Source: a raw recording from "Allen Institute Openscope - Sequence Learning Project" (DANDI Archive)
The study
Head-fixed mice on a running wheel passively watch three 2 s natural movie clips (A, B, C) while a multi-plane two-photon microscope images four visual areas at two depths each. It asks whether cortical neurons come to predict a trained A-B-C sequence, and whether this is common to several areas.

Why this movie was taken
It is one of many recordings, not chosen for what it shows, from a random-order session with no earlier A-B-C training on record. Awake female mouse 703102, 129 days old, Cux2-CreERT2;Camk2a-tTA;Ai93; posteromedial visual cortex (PM), 179 µm deep, 17 min into the session. GCaMP6f in upper-layer excitatory neurons brightens when a cell fires. Left: fluorescence. Right: dF/F against each pixel's median in this clip, 0 to +103%; flickering speckle is noise. 142 frames over 59.32 s, 4 raw frames averaged each (about 0.4 s); 1.2 µm pixels; motion-corrected by the authors, cropped, shrunk and smoothed. Brief events are blurred. Grey is on at 0 s; then from 0.8 s, every 2 s: A C C A grey C B A C B C grey C C A B grey B C A grey B B C grey C C A B grey (last onset 58.9 s). The mouse runs throughout, 43-52 cm/s (3 s means).

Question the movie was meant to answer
Which cells, if any, change fluorescence, when, and is there any relation to the clips or grey screen?

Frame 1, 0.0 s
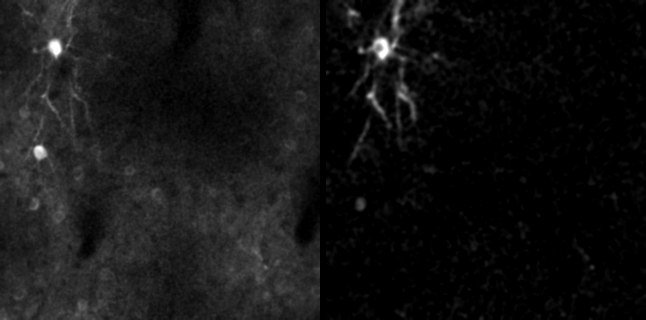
Excitatory neurons of upper cortical layers in PM, a higher visual area, are being filmed at work. They receive input from primary visual cortex, other cortical areas and thalamus, and when they spike, voltage-gated channels admit calcium that GCaMP6f binds, so fluorescence reports recent firing with a decay of several hundred milliseconds. In other work, running and arousal also change the gain of such cells. Here a running mouse sees clips in random order, so the test is whether any cell follows a clip, the grey screen, or neither.

At this moment, with grey on, one neuron is strongly active: its soma and many of its dendrites stand well above their own medians. Calcium shared across the branches fits spikes propagating back from the soma, though synaptic input could contribute. The soma is filled in raw fluorescence, so its nucleus probably contains indicator, and the dimmer centre in dF/F suggests that nuclear calcium has risen less or later than in the cytoplasm. The second bright neuron, below it, is near its median, so its brightness probably reflects high indicator level or steady calcium rather than a current burst. A fainter cell further below is slightly raised. Most other ring-shaped somata are quiet, and the dark gaps are probably blood vessels. Because the activity was already under way when the clip began, its trigger cannot be assigned.

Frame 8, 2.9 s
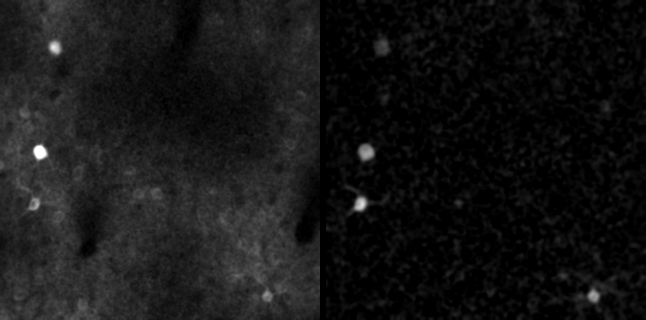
The second bright neuron fires strongly while the screen is still grey: by 0.4 s calcium fills its soma and radiating dendrites, as the first neuron's branches are already fading. Neither burst can therefore be a response to clip A, which starts at 0.8 s. The close succession could reflect shared input or coincidence. Both neurons then recover during A, dendrites first and somata over two seconds or more, probably because thin branches clear calcium faster for their volume. Their somata look filled in raw fluorescence, and the dim centre in dF/F evens out during decay, as expected if nuclear calcium lags the cytoplasm.

During A two other cells take short turns: one at the field's lower edge is raised at 1.3 s, 0.5 s into the clip, and a small soma near the middle of the field rises weakly at 2.1 s, late in A. One event each cannot show tuning.

At 2.9 s two more neurons become active, the cell below the second neuron, with short dendrites showing, and one far across the field. Clip C began at 2.8 s, too close to this averaged frame to separate a C response from late-A or spontaneous firing. Most neighbours stay quiet, so firing is sparse despite steady running.

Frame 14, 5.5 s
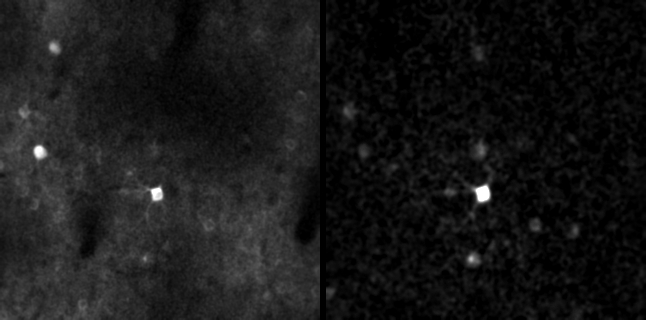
One neuron near the middle of the field now behaves like a candidate for clip C. Quiet at 2.9 s, it fires strongly by 3.4 s with its dendrites filled, dips slightly at 3.8 s, picks up again at 4.2 s, probably from further spikes, and has partly decayed by 5.0 s before firing again by 5.5 s. Both strong rises appear about 0.6 s after a C onset (2.8 and 4.8 s), so it may prefer something shown early in C. Two matching bursts could still be coincidence; the next C, at 10.8 s, is a better test.

The two cells rising at 2.9 s peak at 3.4 s and decay, but do not fire again by 5.5 s, which weakens a reliable C response, though adaptation, variable gain or the different preceding clip could explain the miss. A neuron at the far edge fires with its dendrites at 3.8 s and fades by 4.2 s, and several others show smaller rises from 4.2 s onward, late in the first C. Different cells thus take brief turns, while the second neuron is still slowly recovering.

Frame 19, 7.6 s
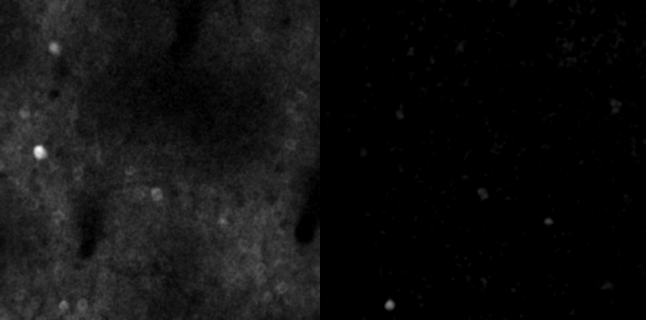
The candidate C neuron falls silent as the second C gives way to A at 6.8 s. Its dendrites have faded by 5.9 s and the soma dips, but it brightens again at 6.3 s before dropping quickly from 6.7 s and reaching near baseline at 7.6 s with its ring shape back. The rebound means a few further spikes during C topped up its calcium, as also happened late in the first C. It does not fire again in the first 0.8 s of A, which fits a preference for C but does not prove it.

Around it, different neurons show brief, weak rises: one toward the corner beyond the first bright neuron from 5.9 s, several at 6.3 s and another at 6.7 s, all late in C. At least four of them also rose late in the first C, the first hint of a repeatable late-C response. One cell at the field's lower edge rises by 7.2 s, about 0.4 s after A begins, and remains raised at 7.6 s. It did the same 0.5 s into the first A, so it may follow early A; the next A, at 14.8 s, will test that. The two bright neurons keep dimming toward their resting level despite continued running.

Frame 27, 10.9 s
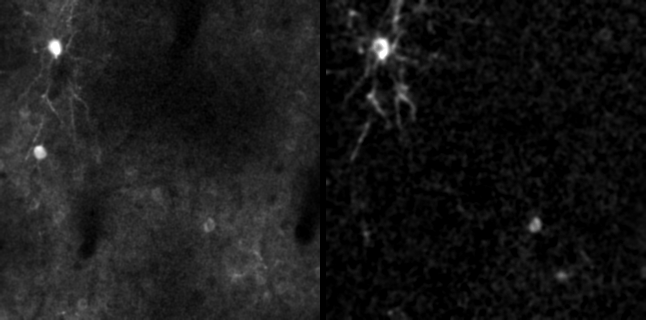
The first bright neuron fires strongly again during a grey period. It is quiet through A and the first part of grey (from 8.8 s), begins to load faintly at 10.1 s and by 10.5 s calcium fills its soma and branches, before C starts at 10.8 s. Its soma rises further by 10.9 s, probably from continued spiking, while the dimmer centre fits a lagging nuclear signal. Both its bursts so far fall in grey, so it may favour grey or anticipate the next clip, but two events could be spontaneous. The second bright neuron has not joined in, which weakens the idea of a fixed pairing.

The lower-edge cell decays by 8.0 to 8.8 s, so any A response is brief. The immediate neighbour of the candidate C neuron rises at 8.0 s, fires strongly with a short process at 8.4 s, 1.6 s into A, and fades by 9.3 s. It is the cell that rose weakly late in the first A, so late A is a candidate drive. A ring-shaped cell and a weaker, elongated structure become active at 10.9 s, too near C's onset to assign. The candidate C neuron is still quiet, and its test comes around 11.4 s.

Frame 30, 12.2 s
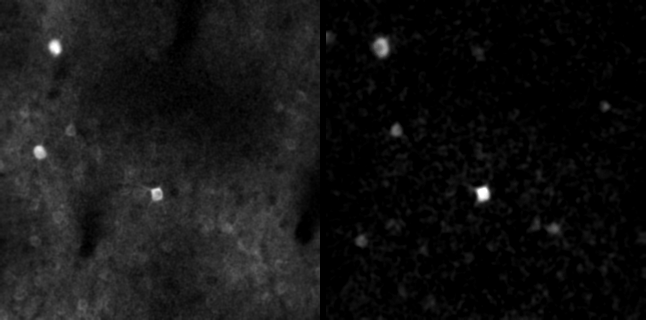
The candidate C neuron passes its test. Quiet at 10.9 s, it fires strongly by 11.4 s with short dendrites visible, about 0.6 s after C began, as after both earlier Cs. Those Cs followed A, C and now grey, so C's own content, rather than the preceding clip, probably drives it. It dips at 11.8 s and brightens again by 12.2 s with a stub of dendrite still showing, the same dip and rebound as in the earlier Cs, which supports the idea that further spikes during C top up its calcium. B, from 12.8 s, will test selectivity.

The first bright neuron's burst is ending: its dendrites fade within about 0.9 s while its soma decays more slowly, so C does not sustain its firing. The ring-shaped cell peaks at 11.4 s and is nearly back down by 12.2 s; its rise began too close to C's onset to credit C securely. Several other cells rise weakly at 12.2 s, about 1.4 s into C. At least three of them also rose late in the previous C, which makes a late-C response plausible.

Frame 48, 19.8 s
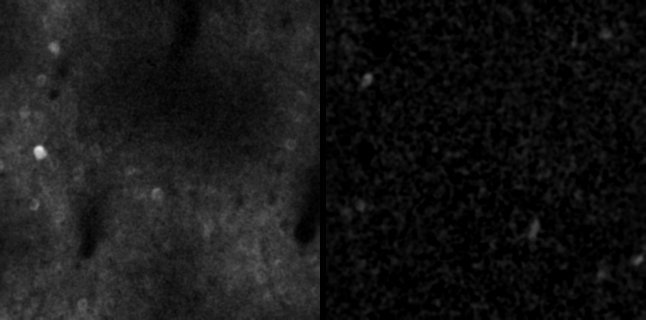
The candidate C neuron now shows selectivity as well as repetition. It is decaying 0.7 s into B (13.5 s) and then silent through the rest of B and A. It is raised by 17.2 s, 0.4 s after the fourth C began, dips at 18.1 s, is strongly active again at 18.5 s with dendrite stubs, then drops 1 s into B (19.8 s). So C probably drives it, regardless of what came before. Several late-C cells recur at 18.5 s.

A also passes its test. The lower-edge A cell, silent at 14.7 s, rises 0.8 s into the third A (15.6 s), and the C neuron's neighbour fires at 16.4 s, 1.6 s in, so early and late A probably drive different cells. A far-corner neuron fires 0.6 to 0.7 s into both Bs (13.5 and 19.4 s), a candidate for early B.

At 17.2 s a distant neuron with radiating dendrites and the cell below the second bright neuron fire together, as they did at 2.9 to 3.4 s. Both times C had replaced A, and neither fired in the Cs after C or grey, so they may need that change; two events are few.

Several scattered neurons are active together at 14.7 s, as B ends; the end of the next B will test them. One is a lower-edge cell next to the A cell, but distinct from it. The first bright neuron finishes its recovery.

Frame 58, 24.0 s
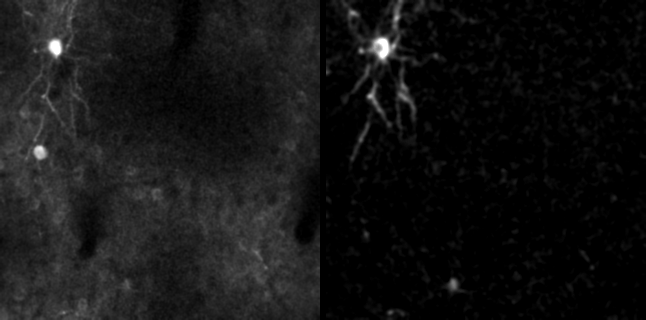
The first bright neuron now looks tuned mainly to grey. It is still quiet at 23.1 s, 0.3 s into grey, yet by 23.6 s calcium fills its branches, and its soma brightens further by 24.0 s. The previous grey burst began somewhat later, after A rather than C, so removal of the clip or the grey screen itself probably triggers it; anticipation of the next clip remains possible. The link is not absolute: at 21.5 s, 0.7 s into C, it fires weakly, with faint branches and a small somatic rise. The second bright neuron has not joined by 24.0 s.

The B-ending idea also gains support. Quiet at 19.8 s, about eight scattered neurons are active together at 20.6 s, just before C, then mostly fade by 21.0 s. At least four also fired as the previous B ended, suggesting a brief shared response to a late feature of B. The lower-edge A cell is not among them, so its A link stands.

The candidate C neuron responds to its fifth C: silent at 21.0 s, strongly active by 21.5 s, dipping at 21.9 s, rebounding by 22.3 s, then falling quickly in grey. The ring-shaped cell also rises early in C and fades within about 0.4 s, so grey is not a requirement for it. Several other cells fire late in C.

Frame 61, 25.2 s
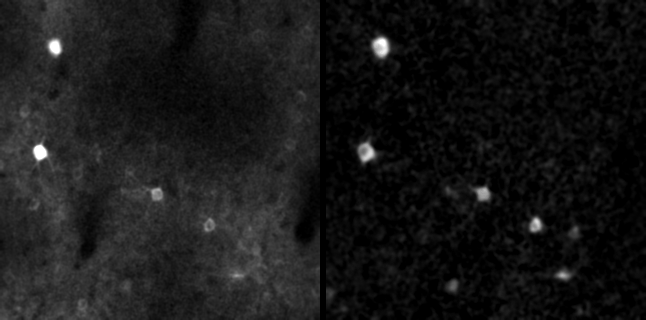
The second bright neuron now joins this grey period. Near its median at 24.0 s, it fills with calcium through its soma and radiating dendrites by 24.4 s, about 0.4 s before C. The first neuron's branches are then already fading, the same order as in the opening grey, which revives the idea of shared grey-related drive with different delays. Because the second neuron stayed out of the grey at 8.8 to 10.8 s, that coupling must be unreliable, or the match is coincidental. Both neurons lose their dendritic signal within about 0.8 s while their somata stay raised.

C begins at 24.8 s, and by 25.2 s the candidate C neuron is active with a faint dendrite, a sixth response in six Cs. The ring-shaped neighbour, quiet at 24.8 s, rises with it. It is the cell that rose at 10.9 and 21.5 s, so an early-C response becomes likelier, and its rises after grey are the larger ones. The small elongated structure, perhaps a dendrite, that brightened with it at 10.9 s does so again. The raised lower-edge cell weakens.

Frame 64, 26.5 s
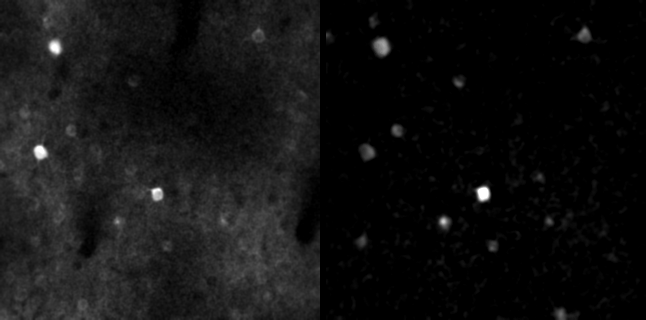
The candidate C neuron confirms its sixth response in six Cs and again fires in two waves. Its calcium climbs to a strong level by 25.7 s, slips at 26.1 s and rises again by 26.5 s, 1.7 s into C. GCaMP6f can only decay without new spikes, so the rebound means renewed firing. A dip and rebound has followed every C so far, 1.0 to 1.3 s in, so two features of C may drive it, with slightly variable timing.

The ring-shaped neighbour fades by 25.7 s and is gone at 26.1 s, so its early-C response is brief. Late in C, several scattered neurons rise weakly at 26.1 to 26.5 s. At least four of them also rose late in earlier Cs, so late features of C probably drive them.

The two bright neurons keep decaying as their dimmer centres even out, consistent with lagging nuclear calcium; C does not re-excite them. A second C follows at 26.8 s and will test repetition.

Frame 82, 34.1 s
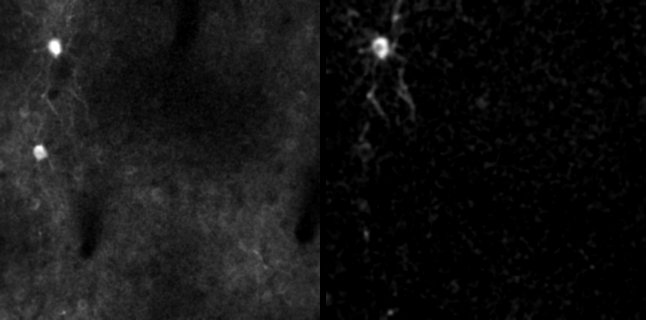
The population firing at the end of B recurs a third time. Only two neurons are clearly raised 0.8 s into B (31.6 s), one of them the far-corner early-B candidate, but about eight scattered cells are active together at 32.8 s, just as B gives way to grey, and all are quiet by 34.1 s. Most also fired at earlier B endings. The three Bs were followed by A, C and now grey, so a late feature of B probably drives this brief shared response, not the next stimulus.

The first bright neuron then fires in grey again. At baseline at 32.8 s, it starts to load faintly by 33.2 s, 0.3 s into grey, and by 33.7 s calcium fills its soma and dendrites, with the nucleus lagging. Three consecutive grey bursts after A, C and B favour grey itself or clip removal, though anticipation remains possible. The second bright neuron shows only a faint rim so far.

The candidate C neuron partly resets at 26.9 s, fires strongly again in the second C, then declines into A and is quiet by 30.3 s. Its neighbour fires then, 1.5 s into A, as in all three earlier As, so late A probably drives it. The lower-edge A cell also responds, weakly, early in this A.

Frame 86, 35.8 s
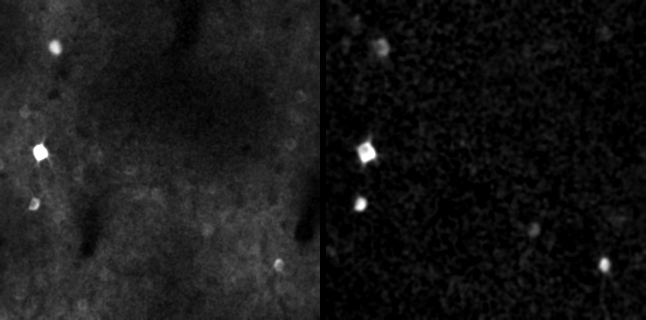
The second bright neuron again fires late in grey, just behind the first. By 34.5 s, 0.3 s before B, calcium fills its soma and long dendrites while the first neuron's branches have already faded. This is the third such order in four greys, and all three onsets, near 0.4, 24.4 and 34.5 s, come roughly 1.6 s into grey. Shared grey-related drive with different delays is therefore likelier than coincidence, though its absence at 8.8 to 10.8 s shows it is unreliable. Its branches stay full at 34.9 s and are nearly empty by 35.8 s, while the soma remains high and its nucleus lags.

As B proceeds, the cell below it rises by 35.3 s and strengthens by 35.8 s, and a neuron far across the field fires at 35.8 s with a thin process. Two far-corner cells rise briefly at 35.3 s, and one of them has now fired 0.4 to 0.8 s into all four Bs, so early B probably drives it. The cell below the second neuron was also raised early in the previous B, but it has fired around C too, so its B link is weaker. The end of B, at 36.8 s, will test the population response again.

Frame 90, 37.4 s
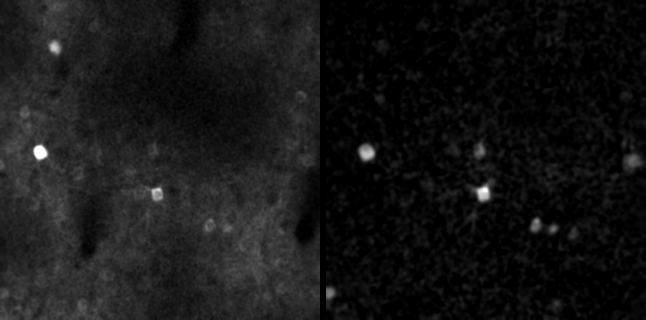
The scattered population fires together at the end of B for a fourth time. About seven cells, several only weakly, rise at 36.6 s, 0.3 s before C replaces B, and most have faded by 37.0 s. The strongest has fired at every B ending so far. The four Bs were followed by A, C, grey and now C, so a late feature of B remains the best explanation. The two neurons raised at 35.8 s do not last that long: the cell below the second bright neuron drops sharply by 36.2 s, and the far one peaks then and fades, so different cells probably follow different moments of the clip.

As C begins, two adjacent cells become active at 37.0 s, one dimming by 37.4 s as the other strengthens; the second is the ring-shaped cell that has risen early in most earlier Cs. The candidate C neuron then fires with its dendrites at 37.4 s, 0.6 s into the eighth C, its usual delay. The second bright neuron keeps recovering as its nucleus evens out.

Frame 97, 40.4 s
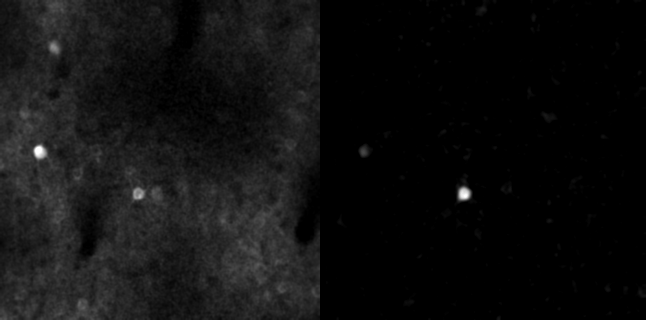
A second neuron is now clearly tuned to a different clip. The immediate neighbour of the candidate C neuron is silent 0.7 s into A (39.5 s), rises by 40.0 s and is strongly active at 40.4 s, 1.6 s into A. It is the cell that fired 1.3 to 1.6 s into all four earlier As, so late A probably drives it. Adjacent cells with different preferences fit the largely mixed tuning known in mouse primary visual cortex (PMC4974656). The lower-edge A cell also responds, weakly, at 39.5 s, its fifth A in five.

The candidate C neuron completes its eighth response in two waves: a dip at 37.9 s, renewed firing with dendrites at 38.3 s, then a steep fall to weak by 39.5 s. The dip and rebound has appeared in every C so far, though shallow in some, which strengthens the idea of two driving features in C.

Several scattered neurons fire late in C, at 38.3 to 38.7 s, and most are quiet by 39.5 s, adding to the late-C pattern. The second bright neuron is still recovering, with no new burst.

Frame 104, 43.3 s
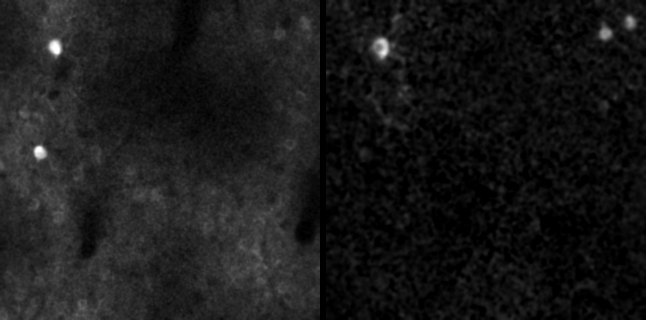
The first bright neuron fires in grey again, its fifth grey in five, counting the burst already under way when the clip began. Still quiet at 42.1 s, by 42.5 s calcium fills its branches, 0.3 s before B. The soma, with more volume to load, peaks only from 42.9 s, and the branches are fading by 43.3 s. This onset, up to 1.6 s into grey, is later than the last two, at about 0.3 and 0.8 s, so grey or clip removal probably enables firing rather than fixing its timing. The second bright neuron keeps decaying with no new burst, so the proposed coupling fails a second time.

The late-A neighbour drops sharply by 40.8 s, as A ends, and is gone at 41.2 s, so grey does not sustain it.

Two far-corner neurons are active at 43.3 s, 0.5 s into B. They are the pair that rose at the same delay in the previous B, and one has fired early in every B, so early B probably drives them. The cell below the second neuron, raised at that delay last time, is not yet up, weakening its early-B link.

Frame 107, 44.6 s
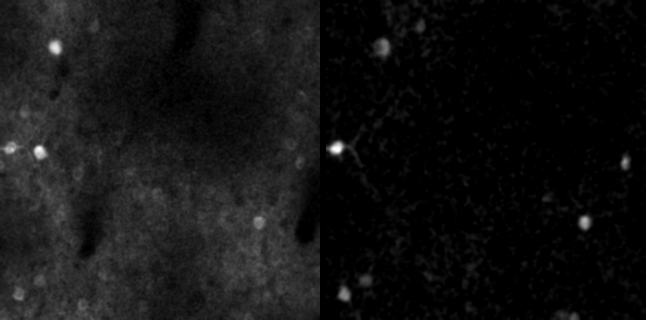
The scattered population fires together at the end of B for a fifth time. Only a lower-edge cell and a left-flank neuron are clearly newly active at 44.2 s, and the latter has faded by 44.6 s. By then, 0.2 s before the next B, about seven scattered cells are raised, some weakly. The strongest, beside the second bright neuron, goes from quiet to a calcium-filled soma and forked dendrite within one frame, fitting a brisk burst with spikes spreading back into its branches. The five Bs were followed by A, C, grey, C and now B, so a late feature of B remains the best explanation. The next B ends at 46.8 s, testing whether this survives immediate repetition.

The far-corner pair fades by 44.2 s, one cell before the other, consistent with a brief early-B response. The cell below the second bright neuron never clearly rises, further weakening its early-B link. The first bright neuron keeps recovering as its nucleus evens out, so B does not re-excite it.

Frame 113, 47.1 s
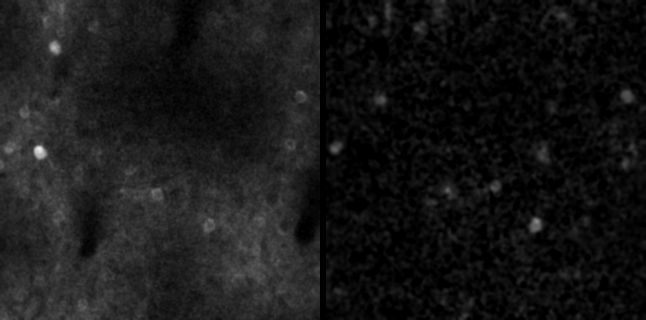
The end-of-B response survives immediate repetition, and again it recurs cell by cell. At least five of the neurons active at 44.6 s, most of them also active at earlier B endings, fall almost to baseline by 45.4 s, then rise again by 46.7 s, 0.1 s before C replaces B. The strongest, beside the second bright neuron, begins weakly at 46.3 s, then fills with calcium and shows a short dendrite. The order also repeats: a left-flank and a lower-edge neuron lead at 46.3 s, about 0.4 s before the rest, and the left-flank cell again fades first. A late sequence of features in B therefore probably drives this ensemble, and any adaptation is too weak to silence it.

Early in B, a neuron beside the first bright one and a far-corner neuron fire at 45.4 s. The latter has now fired early in all six Bs, while its partner in the last two non-repeated Bs stays quiet, so one early-B response is firm and the other is not. By 47.1 s the ensemble is mostly quiet and several other neurons rise, 0.3 s into C. The strongest of these is the early-C ring-shaped cell. It was also weakly raised at 45.4 to 45.9 s, so its preference for C is not absolute. The first bright neuron has returned to its median and is still dimming.

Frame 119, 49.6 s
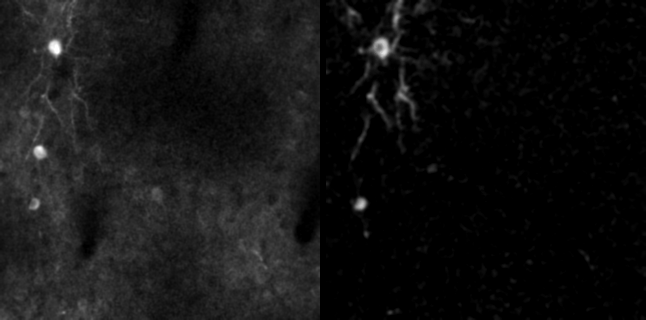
The first bright neuron fires in grey for the sixth time in six. It is already loading weakly at 49.2 s, 0.3 s into grey, and by 49.6 s calcium fills its soma and branching dendrites while its nucleus lags. This onset, after C, resembles the early ones at 33.2 and 23.6 s, so grey or clip removal remains the likeliest drive, though anticipation is possible. The second bright neuron has not yet joined.

Before that, the candidate C neuron gives its ninth response in nine: strong with dendrites 0.7 s into C, a sharp dip at 48.0 s, a rebound at 48.4 s, then decline into grey. A dip and rebound has now marked all nine, which strengthens the case for two driving features in C. Scattered weaker cells again fire late in C.

A cell between the two bright neurons fires at 48.8 s, just before the switch to grey; it also rose, more weakly, around the end of several earlier Cs, so late C may drive it. The cell below the second neuron bursts with short dendrites at 49.2 s, having earlier fired around C and B, which further weakens its early-B link.

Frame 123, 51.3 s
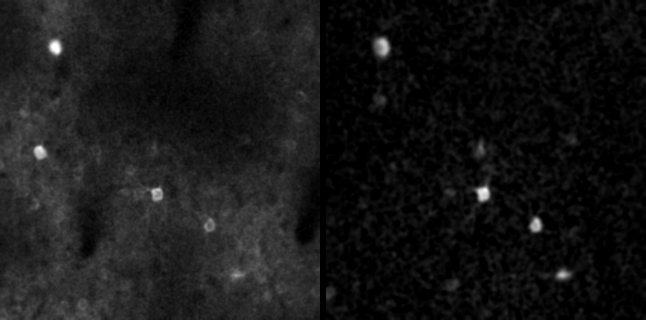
The candidate C neuron answers its tenth C in ten. It is quiet at 50.9 s, and by 51.3 s, about 0.5 s into C, calcium fills its soma with short dendrite stubs. The ring-shaped neighbour leads it, faint at 50.9 s and strong by 51.3 s, and a small elongated structure rises with them, as after the Cs at 10.8 and 24.8 s. The ring-shaped cell has risen in most Cs, but its response depends on what came before: it gains roughly 70 to 100% after grey, at most about 50% after A or B, and under 30% in Cs that followed C. The grey screen may release it from adaptation, or the change from grey may add to early C. The elongated structure is stronger still in its preference, clearly brightening only when C follows grey. The C at 52.8 s, following C, will test both.

The first bright neuron's soma peaks at 50.1 s. Its branches empty by 50.9 s while its nucleus evens out. The second bright neuron stays out, so the proposed coupling holds in only three of six greys. A lower-edge cell rises at 50.5 s, before C, and is fading by 51.3 s, so C did not trigger it; the same cell rose late in the grey at 22.8 s.

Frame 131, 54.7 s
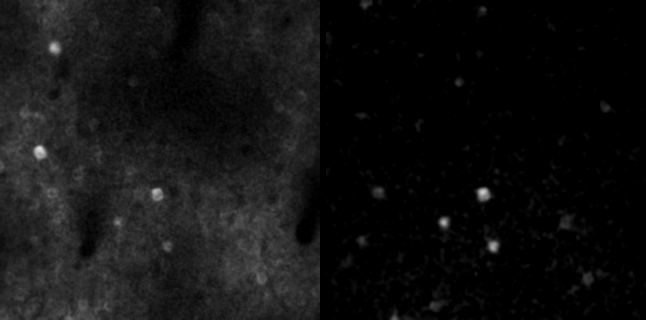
The candidate C neuron fires separately for each of two back-to-back Cs, now eleven responses in eleven. It is still strong at 52.6 s, falls steeply to weak by 53.0 s, just after C restarts, then reloads by 53.4 s with a dendrite stub showing, its usual 0.6 s delay. The reset between repeats shows it follows moments within C rather than firing steadily throughout, with little adaptation. Neither of these two responses shows the usual clear dip and rebound, so the second wave is variable.

The ring-shaped neighbour, gone by 52.6 s, rises again at 53.4 s but weakly, as in the earlier Cs that followed C. So it does not need a change from grey, though grey or recovery from adaptation probably strengthens it.

The late-C response recurs cell by cell: at least four neurons raised at 52.6 s, including two near the candidate C neuron, are up again at 54.3 s, making late features of C a likely drive. A lower-flank neuron bursts at 53.0 s, just after C ends. It has risen at the end of seven of the ten Cs completed so far, whatever followed, so the last moments of C probably drive it. The first bright neuron recovers, unmoved by C.

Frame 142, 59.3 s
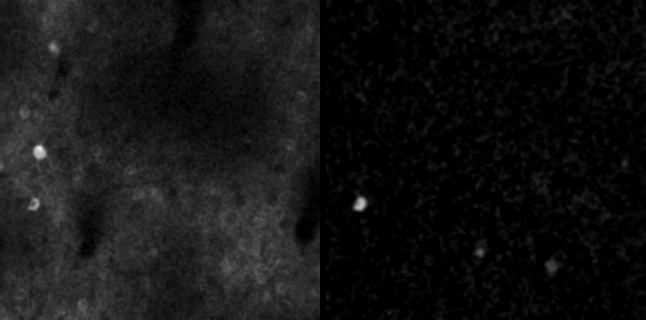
The late-A neighbour gives its clearest response, its sixth A in six. Quiet 0.7 s into A, by 56.4 s (1.6 s in) calcium fills its soma and long dendrites, with no branches left at 57.2 s and the soma near baseline by 57.6 s. Every earlier late-A rise came at a similar delay, so late A probably drives it. Beside it, the candidate C neuron falls to weak by 55.5 s, keeping its record of eleven Cs in eleven. Early in A the lower-edge A cell also fires for the sixth time in six, with two neurons across the field.

The cell below the second bright neuron rises 0.4 s into B, falls, then is strong again 0.5 s into grey, as after the switch at 48.8 s. It may follow several transitions rather than B alone. The far-corner early-B cell barely responds, its first miss in seven. At the end of B the left-flank leader fires at 58.1 s and others at 58.5 to 58.9 s, fewer than before, but two of them have now fired at all seven B endings, so the late-B link holds with a weaker ensemble. The first bright neuron is still quiet at 59.3 s, 0.4 s into grey; its earlier grey onsets ranged from 0.3 to 1.6 s, so its seventh test is left open.

